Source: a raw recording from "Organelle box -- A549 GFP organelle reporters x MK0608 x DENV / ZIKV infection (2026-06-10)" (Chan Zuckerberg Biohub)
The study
Live A549 human lung adenocarcinoma cells carry one GFP organelle marker and one mCherry virus reporter. They are left uninfected or infected with the matching virus (dengue or Zika), with MK-0608, a chemical inhibitor of viral genome replication, or DMSO vehicle.

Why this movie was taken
It is one of 15 fields from well D3 (dengue virus plus 30 uM MK-0608), filmed alongside dengue/DMSO and uninfected wells with either treatment; nobody chose it for what it shows. Top left: GFP-G3BP1, a stress-granule marker. Top right: label-free phase, one plane. Bottom left: mCherry pAL40, a dengue infection sensor; from general knowledge, such sensors are anchored in the endoplasmic reticulum and move to the nucleus when cut by viral protease. Bottom right: merge, GFP green, mCherry magenta. Four frames, at 0, 6, 12 and 18 h after the first; filming began a few hours after virus addition, exact time and dose not given. Scale 0.352 µm per pixel. GFP is a maximum projection that may not span the whole cell depth; the mCherry projection is not specified. Gamma 0.7, fixed contrast, bright parts may saturate; no bleaching, drift or focus correction. Cells can move, divide or detach unseen between frames.

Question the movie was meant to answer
In dengue-exposed cells given MK-0608, do the distributions of G3BP1 and the infection sensor, and the cells' appearance, change over 18 h, and if so in which cells and when?

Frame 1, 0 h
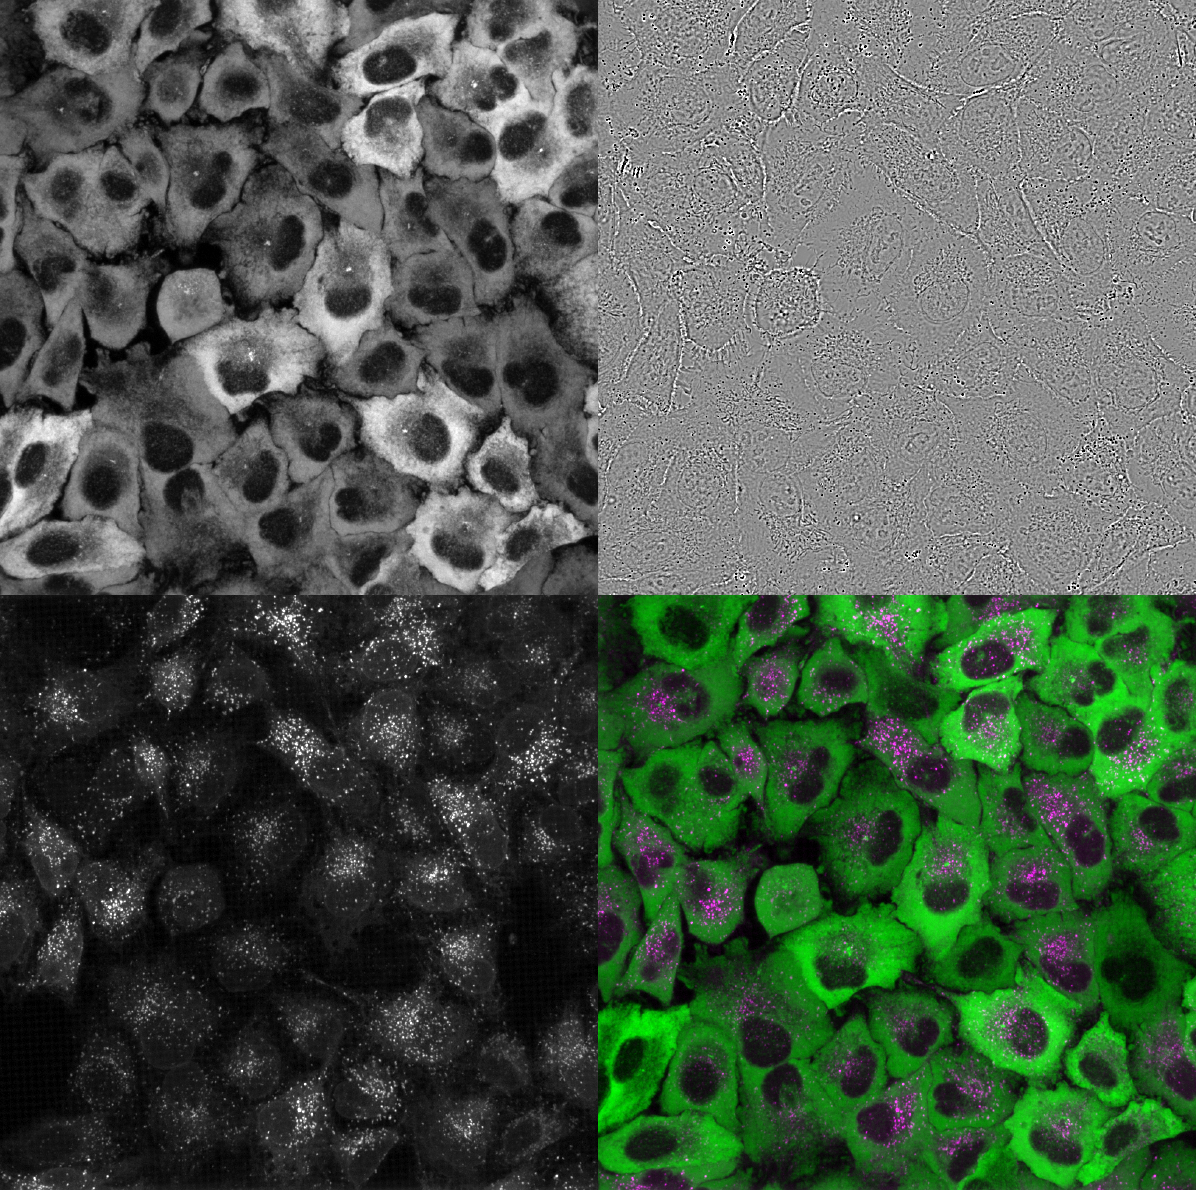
These A549 lung epithelial cells form a nearly confluent sheet and report on two sides of a dengue infection. G3BP1 is an RNA-binding protein that is normally dispersed in the cytoplasm. When translation initiation stalls, it condenses with untranslated mRNA into stress granules. The pAL40 sensor should stay at the ER until the viral protease NS2B-NS3 cuts it and releases mCherry to the nucleus. Dengue translates its incoming genome first, then copies it on ER membranes. MK-0608 is known as a nucleoside analogue that blocks the viral polymerase, so little protease should build up. The test is whether the sensor and G3BP1 stay at baseline over 18 h.

For now the cells look unstressed and give no sign of protease activity. G3BP1 fills the cytoplasm smoothly and leaves nuclei dark, with levels differing between cells, probably through unequal expression. Many cells hold one or a few small juxtanuclear G3BP1 spots, too few to indicate a classic stress-granule response; uninfected cells have them too, and their identity is uncertain. The sensor forms a faint haze that is about as bright over nuclei as in the nearby cytoplasm, often with a thin nuclear rim, as expected for uncut sensor in the ER and nuclear envelope. Much more of it sits in perinuclear puncta, also present without virus and possibly lysosomes retaining degradation-resistant mCherry. One compact, rounded cell lacks a clear nuclear void in G3BP1, so it may be in mitosis or detaching. Uninfected cells and dengue-exposed cells without the drug look the same at this time, so this baseline cannot distinguish drug-blocked infection from uninfected cells or infection too recent to detect.

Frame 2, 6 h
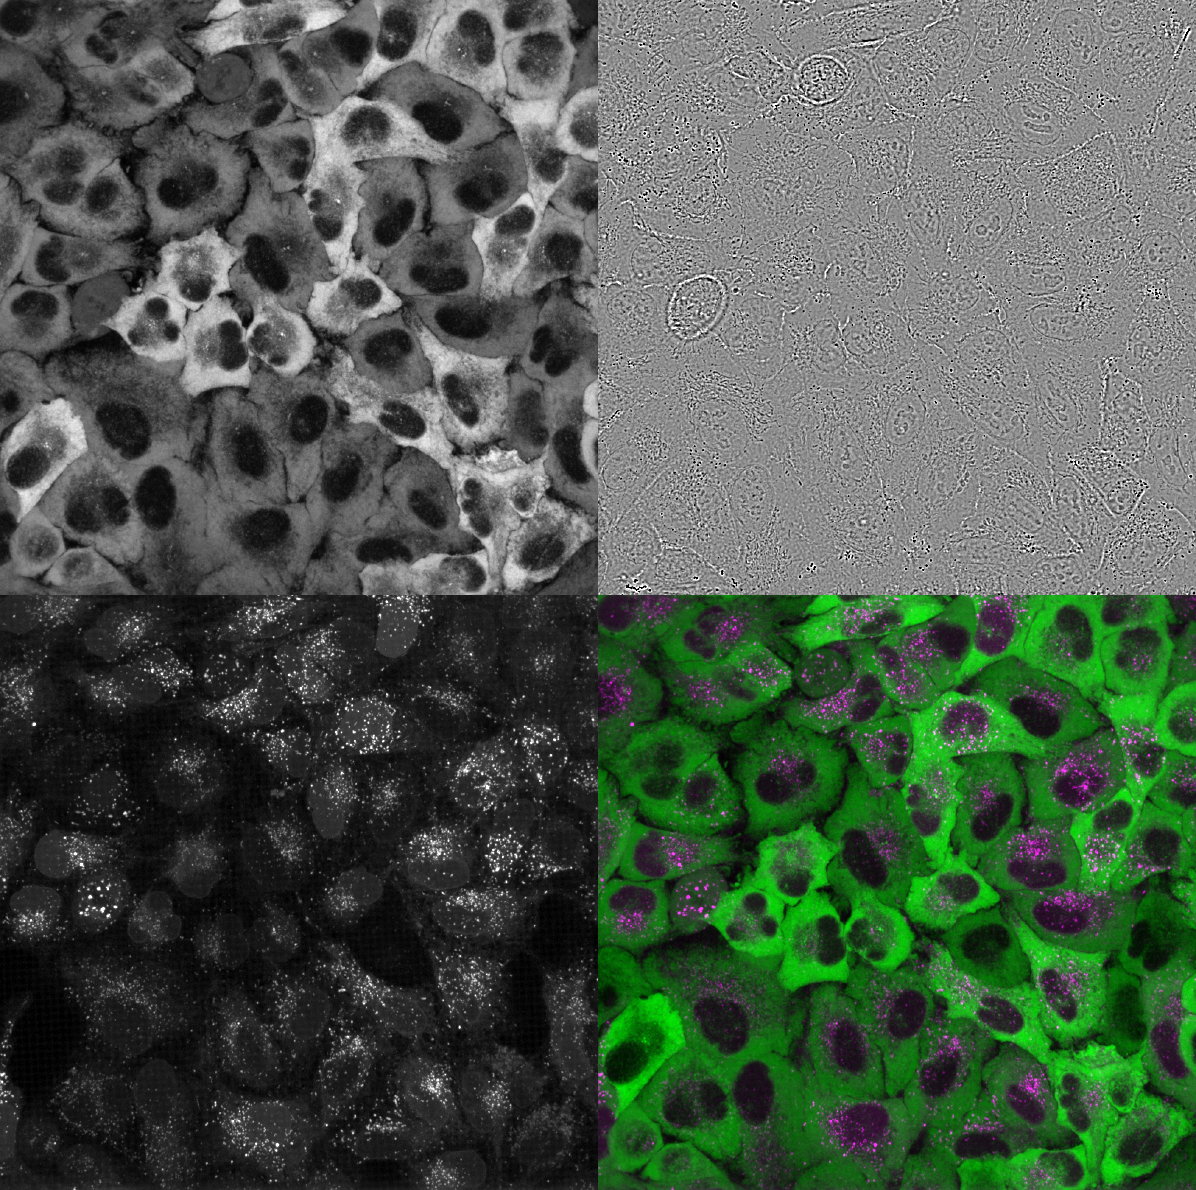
In a few cells the sensor has begun to release mCherry into the nucleus, although G3BP1 shows no stress response. In at least three cells an even mCherry glow fills the nucleus to a sharp edge, two to four times brighter than most of the adjoining puncta-free cytoplasm, a step that out-of-focus haze would not produce. Most other nuclei keep the starting haze, and across the field they cannot be told from uninfected cells at this time. Dengue-exposed cells without the drug are well ahead: in the two fields examined, over half of measured nuclei are already filled. Early sensor cleavage here therefore seems limited or delayed, as expected if MK-0608 restrains genome copying. The few positive cells may contain protease translated from incoming genomes or made after incomplete polymerase block. In a similar ER-anchored reporter in U2OS cells, nuclear signal began about 8 h after dengue infection and did not rise in mock-infected cells (PMC9640912). Most of the brighter mCherry remains in puncta.

G3BP1 stays smooth in the cytoplasm, with only the familiar few small spots, giving no sign of widespread stress-granule assembly.

The sheet is rearranging. Two cells have rounded up with phase-bright rims and G3BP1 spread throughout, probably mitosis after nuclear-envelope breakdown, though detachment is possible. A new cluster of four G3BP1-bright cells may include daughters, but no division was captured. Several cells have lobed or multiple nuclei, a feature partly present at the start and also seen in uninfected wells, so it needs neither virus nor drug.

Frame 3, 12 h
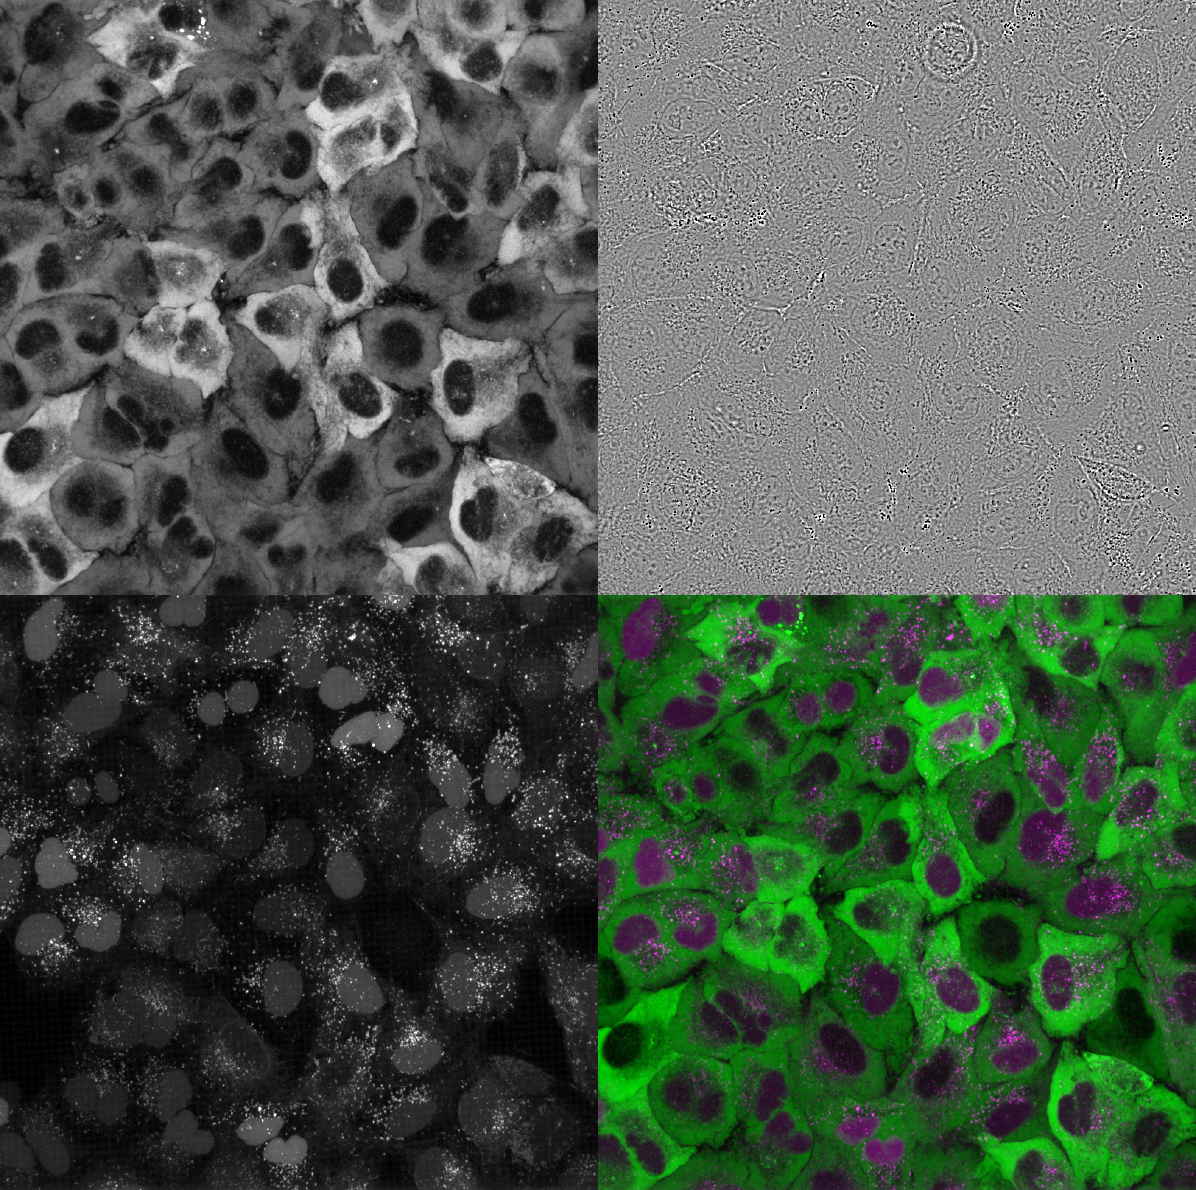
The sensor is now shifting into nuclei in many cells, as expected if viral protease is releasing mCherry from its ER anchor. About half of the measured nuclei are filled to a sharp edge and brighter than the surrounding cytoplasm, against about one in twenty at 6 h. Uninfected cells, with or without MK-0608, show no comparable shift at this time, so dengue rather than drug-driven reporter breakdown is the likely cause. The response still trails dengue-exposed cells without the drug, where roughly three-quarters or more are filled and nuclei are brighter; it resembles those cells at 6 h. This fits infection that MK-0608 slows without stopping. Protease may come from incoming genomes or from replication escaping the block. Neighbouring nuclei range from bright to dark, perhaps because infection, drug effect or sensor expression differs between cells. A few cells contain almost no mCherry, so their dark nuclei say nothing about infection.

G3BP1 stays largely diffuse even where nuclear mCherry is strongest, so sensor release does not by itself bring stress granules. One cell at the sheet's upper edge is the exception: it holds a cluster of bright G3BP1 bodies, and its own nuclei are well filled with mCherry. Such clusters appear in several untreated dengue cells but in neither uninfected field examined, so they are probably infection-linked stress granules, although G3BP1 aggregates are not excluded.

The sheet stays nearly confluent. Near one of the cells that was round at 6 h now lie two small neighbours with matching nuclei, probably its daughters, though the division was not captured. Another cell has rounded up, possibly for mitosis.

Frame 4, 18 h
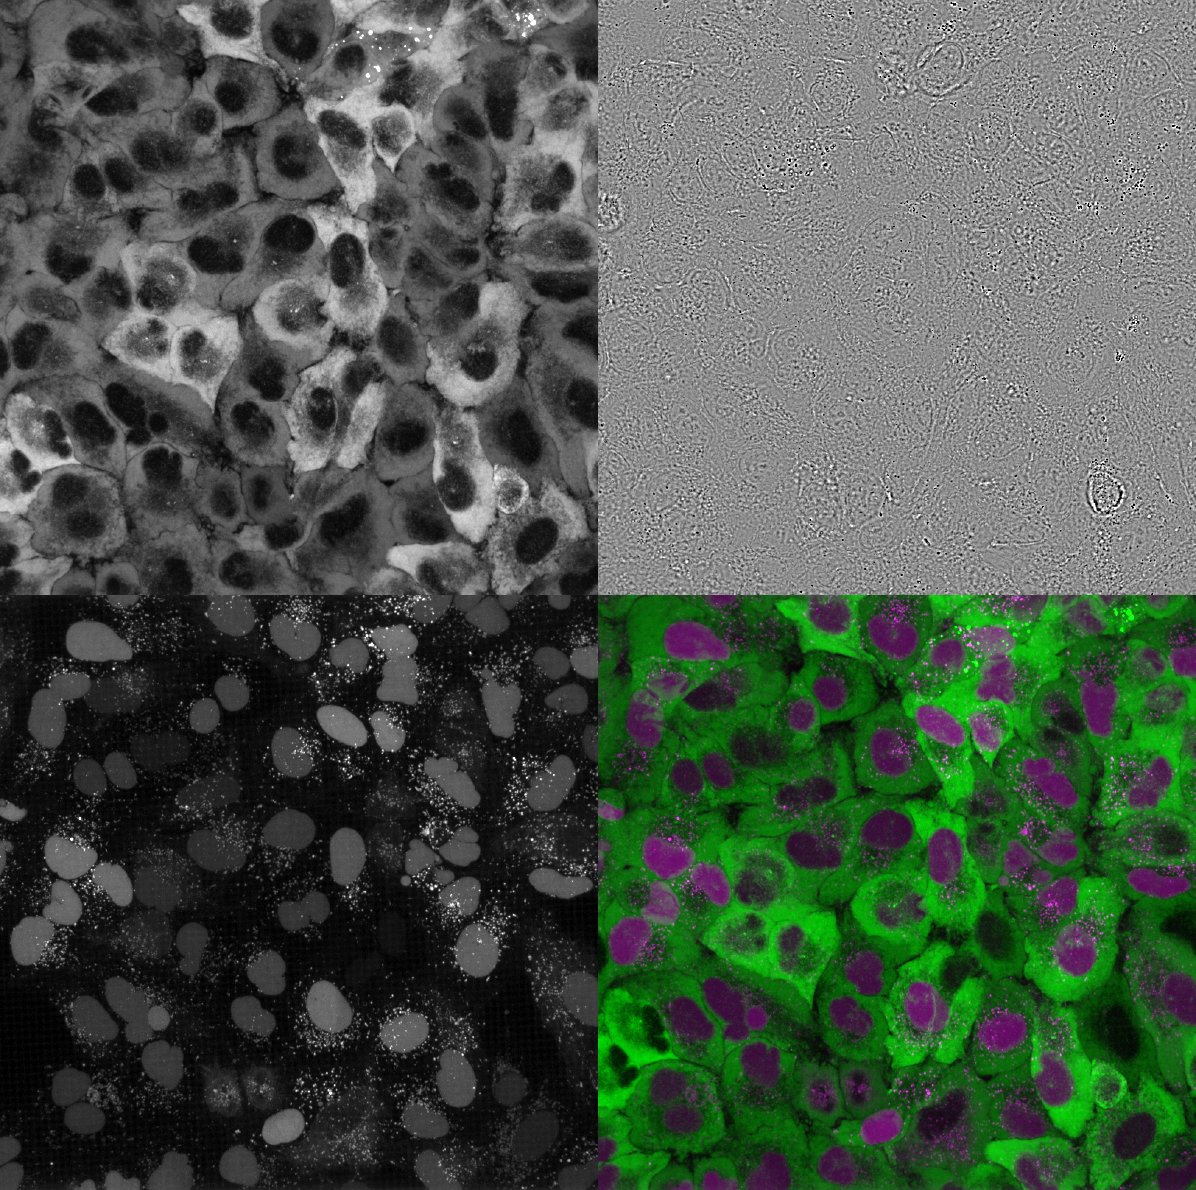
Cleaved sensor has probably kept building up in nuclei. About 70% of measured nuclei now hold smooth, sharply bounded mCherry brighter than their surroundings, up from half at 12 h. Meanwhile the cytoplasmic haze around nuclei falls to roughly half, as expected if the ER pool of uncut sensor is being used up; uninfected cells keep theirs, so bleaching does not explain it. Uninfected cells given the same drug still show almost no nuclear filling, which makes continued viral protease activity despite MK-0608 the best explanation. Dengue-exposed cells without the drug have gone further, with nearly 90% of nuclei filled and brighter, so this sheet looks about 6 h behind them. The lag suggests a slowed infection, but one well per condition cannot measure the drug's effect firmly. Levels still vary and a few nuclei stay dark.

G3BP1 remains diffuse in almost all these cells, so sensor release is not coupled to a general stress-granule response. Two clusters of bright G3BP1 bodies now occupy a different stretch of the upper edge. One lies in a cell whose nucleus is clearly mCherry-positive and whose remaining G3BP1 is dim. They are probably stress granules in newly affected cells, because untreated dengue cells make similar bodies, often more of them, and uninfected fields show none.

The sheet remains nearly confluent, with no widespread cell death. One small cell with a bright G3BP1 rim is now compact and phase-bright. It probably is the angular, phase-dense cell that stood at the same place at 12 h, and it now seems to be shrinking or detaching.

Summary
These A549 cells carry an ER-anchored sensor that should release mCherry to the nucleus when dengue protease cuts it, and G3BP1, which condenses into stress granules when translation initiation stalls. MK-0608 should block genome copying and so limit protease. At 0 h mCherry over nuclei was no brighter than the faint cytoplasmic haze, most of the bright signal lay in perinuclear puncta, and G3BP1 was smooth in the cytoplasm. At 6 h only a few nuclei (about 5%) were clearly filled; at 12 h about half were, and at 18 h about 70%, while the cytoplasmic haze roughly halved. Uninfected cells, with or without drug, stayed near baseline, so viral protease is the likely cause. Untreated dengue cells reached similar stages about 6 h earlier, which fits an infection slowed but not stopped. G3BP1 stayed diffuse in nearly all cells; bright bodies appeared only at the upper edge, in one cell at 12 h and in two clusters at 18 h. The sheet stayed nearly confluent, with occasional rounded cells and no widespread death.

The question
Yes for the sensor, and only locally for G3BP1. Nuclear mCherry is clear in a few cells at 6 h, in about half at 12 h and in most at 18 h. G3BP1 changes only in the few cells with bright bodies. Cell appearance changes little beyond rearrangement, rounding and probable division. The comparison fields make dengue the likely cause: uninfected fields show 14% or fewer filled nuclei throughout, while dengue/DMSO fields show 55-60% at 6 h and nearly 90% at 18 h. MK-0608 therefore seems to delay the response. That rests on two fields from one well each for dengue with and without drug, and one uninfected field per treatment; the untreated dengue fields also had more gaps. Six-hour intervals leave onset in individual cells unknown.

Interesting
1. Infection proceeds despite a polymerase inhibitor. If MK-0608 is 7-deaza-2'-C-methyladenosine, as I know it, reported half-inhibitory doses for several flaviviruses, including dengue, are 5-15 µM (PMC4862633), so 30 µM could leave some replication. The delay is fairly certain in these fields; its cause is not. Viral RNA counts and a dose series would separate escaping replication from translation of incoming genomes.

2. Bright G3BP1 bodies appear in very few cells, and in the two whose nuclei are easily read the nuclei are mCherry-positive. Similar bodies occur in more of the untreated dengue cells but in neither uninfected field after the start, so infection-linked stress granules are likely, with moderate confidence. Dengue-infected Huh7 cells formed few or none and resisted arsenite-induced granules (PMC5225315), so their rarity here may reflect viral suppression as well as the drug. Cycloheximide should dissolve true granules, and eIF3 staining should mark them.

3. As nuclei brighten, the cytoplasmic haze fades while puncta persist. The haze holds steady in uninfected cells, so it is probably the cuttable ER pool. The puncta, also present without virus, may be lysosomal mCherry unavailable for cleavage. I am confident of the fading and unsure of their identity. LAMP1 staining plus an uncleavable sensor would test this.

